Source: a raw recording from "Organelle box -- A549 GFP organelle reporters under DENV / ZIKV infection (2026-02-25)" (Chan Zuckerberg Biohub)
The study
Live A549 human lung adenocarcinoma cells, each well carrying one GFP-tagged organelle marker, are imaged in 3D every 6 h on a spinning-disk confocal in two uninfected wells, one Dengue-virus well and one Zika-virus well. The collection allows organelle markers to be compared across these conditions.

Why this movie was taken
It is one of 9 fields from the Dengue well (C1) with this marker; it was not chosen for what it shows and may be uneventful. Left panel: GFP-tagged EDC4, a P-body marker, as the archive's maximum projection, which may not span the cells' whole depth (gamma 0.7, fixed contrast; brightest parts can saturate). Right panel: label-free phase reconstructed from brightfield, one plane of the same field. Only 4 frames, at 0, 6, 12 and 18 h after the first; filming began a few hours after virus was added, dose not given. 0.352 µm per pixel. No channel shows which cells are infected. Cells may move, divide or detach unseen between frames. Bleaching, drift and focus are uncorrected. Fields of one well may overlap and are not independent replicates.

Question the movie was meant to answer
Do the EDC4-GFP signal and its distribution, or the shape and number of the cells, change over 18 h in a well given Dengue virus, and if so how?

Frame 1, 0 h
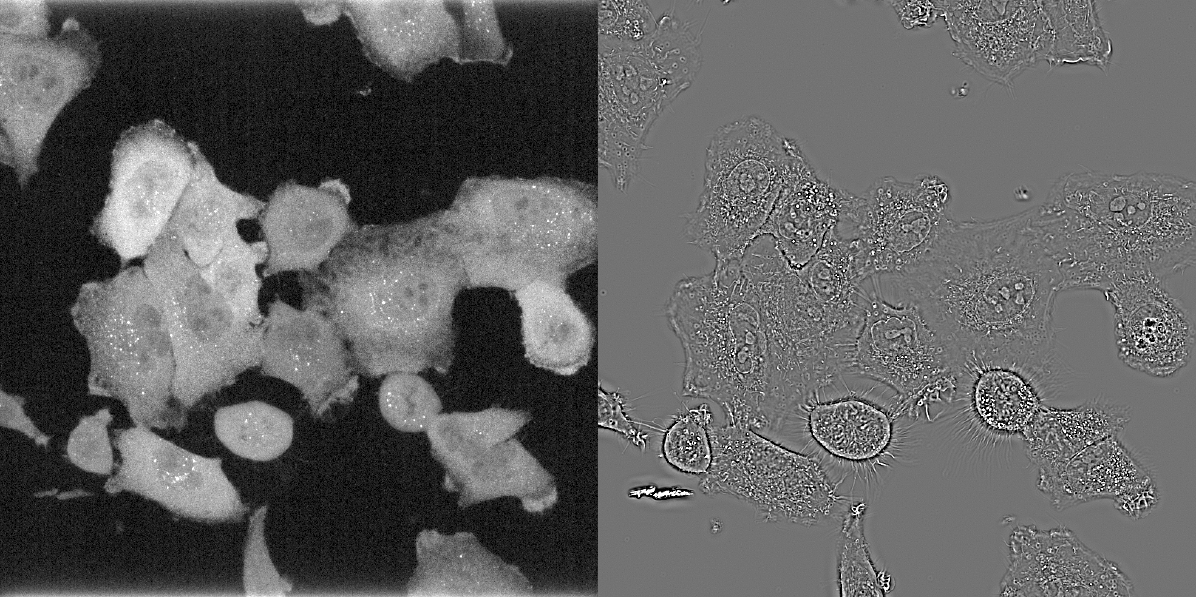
These A549 lung epithelial cells carry EDC4-GFP. EDC4 is a scaffold that brings the decapping enzyme DCP2 together with its activator DCP1, helping strip caps from mRNAs before XRN1 degrades them. EDC4 exchanges between the cytosol and P-bodies, condensates of repressed mRNA and decay factors, so puncta report how much of it is condensed. Dengue virus translates and replicates its capped RNA at the ER. In other work West Nile virus, a relative, reduced the size and number of P-bodies in HeLa cells, and flavivirus subgenomic RNA inhibits XRN1 [PMC5309953]. The experiment asks whether that balance shifts here.

Now, a few hours after virus addition, P-bodies are present in many cells: bright puncta stand out from a diffuse cytosolic pool, often clustered beside dimmer nuclei. Their number varies widely between neighbours, from dozens to almost none, as does the diffuse signal. That probably reflects differences in expression, cell cycle or thickness, and cannot identify infected cells. Most cells are spread in a loose, subconfluent island. Two are rounded, anchored by radiating retraction fibres, as in entry to mitosis or weakened adhesion; both keep distinct puncta, the smaller one most clearly, which argues against full mitosis, when P-bodies usually dissolve. One cell at the island's edge contains conspicuous vacuole- or droplet-like bodies. Widespread cell damage is not evident.

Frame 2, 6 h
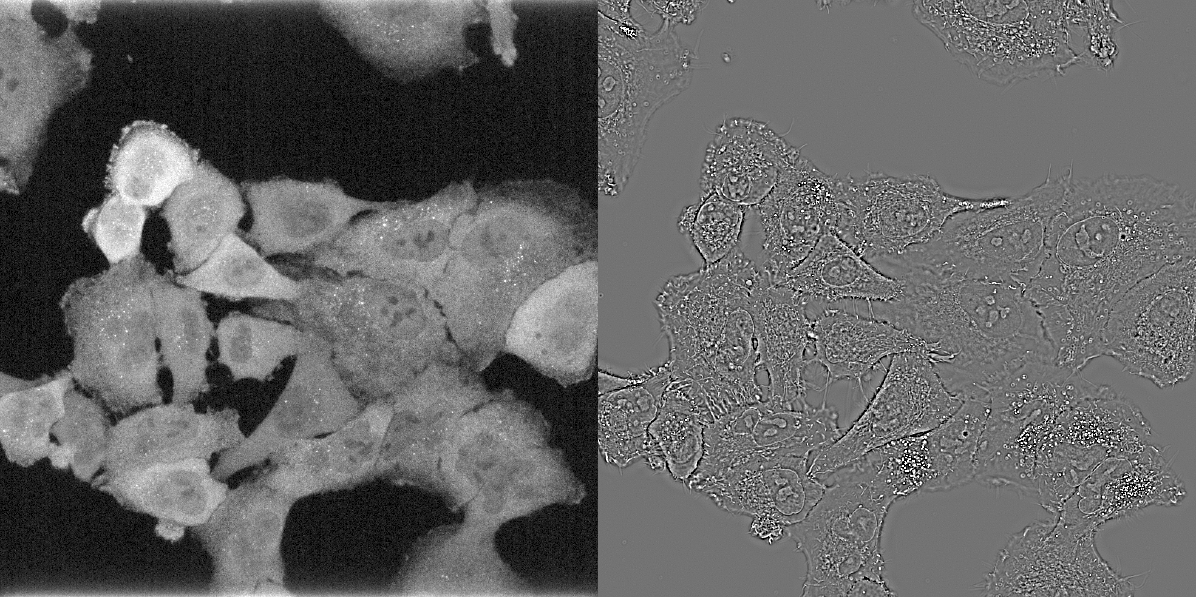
The island has closed up: cells spread into the open space where the rounded cells stood and now touch along most of their borders, and covered area rises from roughly 48 to 59% of the field. Neither rounded cell with retraction fibres remains. Flattened cells occupy their place, so the rounding was probably reversible, through division or re-adhesion, although a 6 h gap prevents tracing. Two adjoining, strongly EDC4-GFP-positive cells stand where one bright cell was, possibly daughters. No widespread loss of cells is evident.

Meanwhile EDC4 looks less condensed. P-bodies are fainter and sparser in many cells, and the large central cell keeps only weak puncta, yet diffuse EDC4 persists and some neighbours retain clear clusters. This dimming is not specific to virus: uninfected fields also lose bright puncta over the same interval as their cells spread. P-bodies may shrink as cells recover from handling, spread or move through the cell cycle, though bleaching could contribute, and the central cell's softer phase detail makes a focus change plausible there. A Dengue contribution is possible but cannot be separated. Several cells at the newly filled border contain dense phase granules, perhaps lipid droplets or vesicles; these do not identify infection.

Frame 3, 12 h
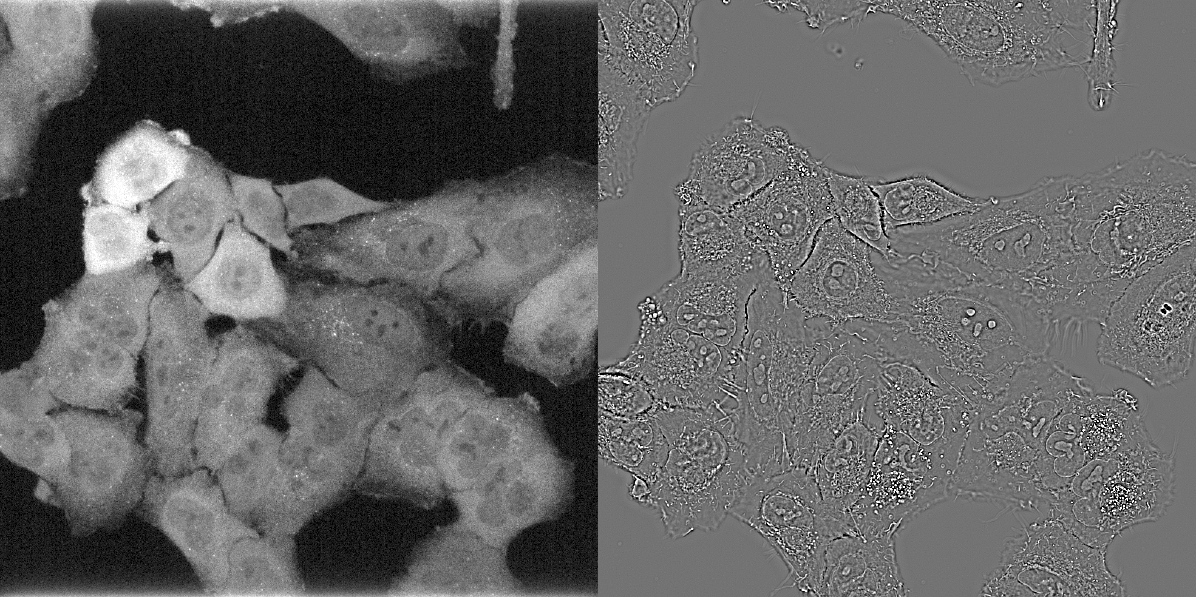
The cells keep spreading and rearranging as an epithelial island, and P-bodies differ from cell to cell instead of vanishing together. The large central cell now has a clear cluster of EDC4 puncta beside its nucleus, where only weak ones showed at 6 h. EDC4 can probably recondense or bring small P-bodies together, though this cell's phase detail is also sharper than at 6 h, so a focus change could have revealed them. Its nucleoli have become smaller and rounder, perhaps because ribosomal RNA synthesis has slowed, an early hint of stress in this cell. On the far side of the island, the place of a broad cell that had many puncta is taken by two close-set nuclei with few, faint puncta, beside an elongated cell with a small cluster. These may be daughters of an unseen division or neighbours that moved in, so P-body loss within one cell cannot be claimed. The brightest cells show mostly diffuse EDC4.

Cells have narrowed the gaps inside the island, while the central cell's outer margin has drawn away from its neighbour, leaving a gap fringed by fine fibres, so contacts are remade rather than simply added. Two small adjoining cells occupy the free edge where one tailed cell lay, probably daughters of an unseen division. No widespread rounding or cell loss suggests overt cytopathic damage, but infection without it remains possible.

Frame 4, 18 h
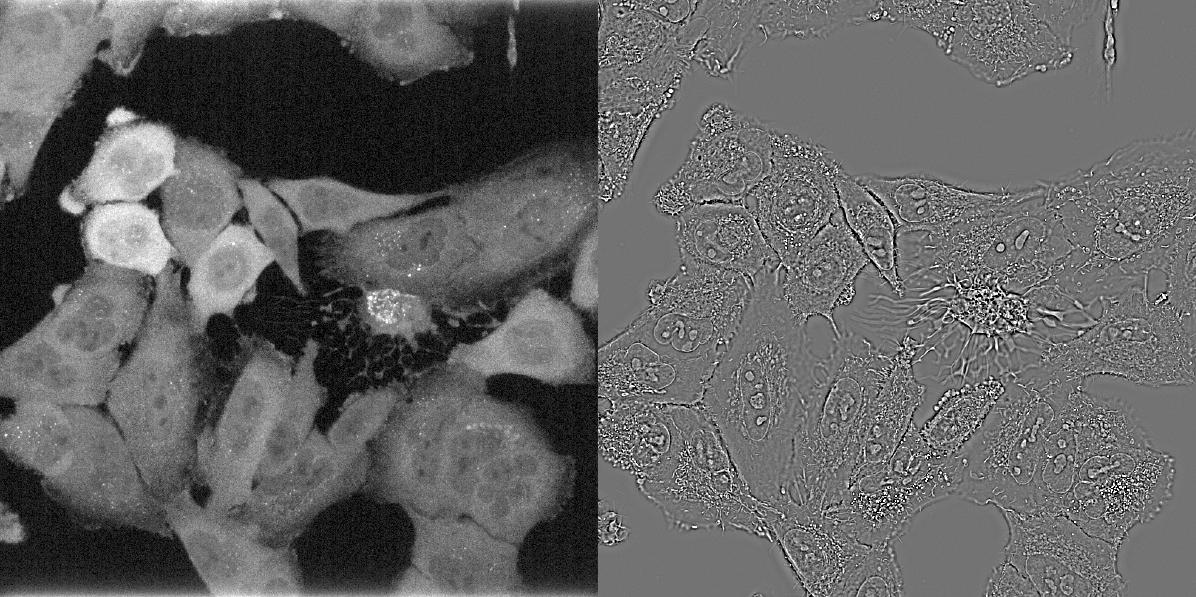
The large central cell has lost its spread shape within 6 h: its body has contracted to a small, irregular mass, roughly a quarter of its earlier footprint, leaving radiating retraction fibres and a branched web of thin EDC4-GFP-containing strands where its sheet lay. Adhesions probably held those strands while actomyosin pulled the body in. The fibre-fringed gap and compact nucleoli at 12 h may have been early signs.

EDC4 is now packed into many bright, crowded puncta in one half of that body. Contraction crowds existing P-bodies together, but a maximum projection does not add their brightness, so their larger, brighter look suggests that some have also grown or merged, as under stress, or that EDC4 has aggregated in a dying cell. Persisting puncta argue against ordinary mitosis. The cells rounded at 0 h were smooth and even, unlike this ragged mass, so early death is more plausible here, virus-induced or not, though re-spreading cannot be excluded.

The damage may not stop at one cell. A narrow neighbour beside it carries a row of bead-like blebs along its margin, and a few cells elsewhere have beaded edges, as stressed or dying cells can. Other neighbours stay attached, some narrower around the new gap. The cell across the collapsed one's inner border keeps clear P-bodies, a few large, while others remain mostly diffuse, so EDC4 condensation changes cell by cell, without a uniform loss that could be assigned to Dengue.

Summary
EDC4 helps activate mRNA decapping and moves between the cytosol and P-bodies, so its puncta report condensation, not decay activity itself. At 0 h these A549 cells form a loose island, and P-bodies range from many to almost none per cell; two rounded cells keep theirs. By 6 h the cells have spread and closed gaps, and flat cells occupy the places of the two rounded ones. Puncta are weaker in many cells, including the large central one, while diffuse EDC4 persists; uninfected fields show the same early dimming. At 12 h the central cell shows a clear cluster beside its nucleus and compact, round nucleoli as other cells stay mostly diffuse, so condensation seems to differ cell by cell, although focus could contribute. By 18 h that cell has contracted to a small, ragged body on radiating strands, with crowded, bright EDC4 puncta, and a neighbour has a blebbed margin. Most other cells remain attached, and more cells occupy the field than at 0 h, through division or migration. Stress or early death could explain the contraction; its cause is unknown.

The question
The movie answers partly. EDC4 distribution changes: puncta weaken in many cells between 0 and 6 h, then differ between neighbours at 12 and 18 h, with striking concentration in one contracting cell at 18 h. The early weakening also occurs in three uninfected fields, so it is not evidence for Dengue. Mean EDC4-GFP within cells falls by about a sixth over 18 h, but one uninfected field falls by a similar fraction and another rises, and bleaching, focus and cell thinning prevent a firm statement about total EDC4. Cells spread and pack together from 0 to 12 h, from about 48 to 63% of the field, and cell number appears to rise. One cell collapses conspicuously by 18 h and a few others show beaded margins, without widespread cell loss. Two further fields of the Dengue well also contain strongly blebbed cells at 18 h, whereas the three uninfected fields compared show none. That hints at late cytopathic damage, but fields of one well are not independent and no channel shows infection, so it cannot be assigned to Dengue.

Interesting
1. The central cell's P-bodies appear to weaken, return and crowd together before or during its collapse, and its nucleoli round up first. Condensation and slowed ribosomal RNA synthesis might accompany stress preceding death; confidence is low, from one cell. Image every few minutes in 3D with a caspase or membrane-integrity dye, then stain for viral antigen and count blebbed cells in every well.

2. The brightest cells remain mostly diffuse at 12 and 18 h. EDC4 abundance alone may therefore not set condensation; mRNA supply or partner proteins may limit it. Confidence is moderate for the pattern and low for the cause, because bright cytosol and saturation can hide puncta. Measure EDC4 per cell against DDX6 or DCP1 puncta.

3. Several lobed nuclei crowd together in the granule-rich cells at the island's outer end from 6 h onward. A border between these cells shows at 6 and 12 h, and at 18 h it is hard to see and a blurred arc of puncta lies beside the nuclei. These may be multinucleate cells from failed cytokinesis or fusion, or simply overlapping neighbours; confidence is low. Lobed and paired nuclei also occur in uninfected fields, so they may be ordinary for these cells. Membrane and DNA labels with frequent imaging would distinguish these.

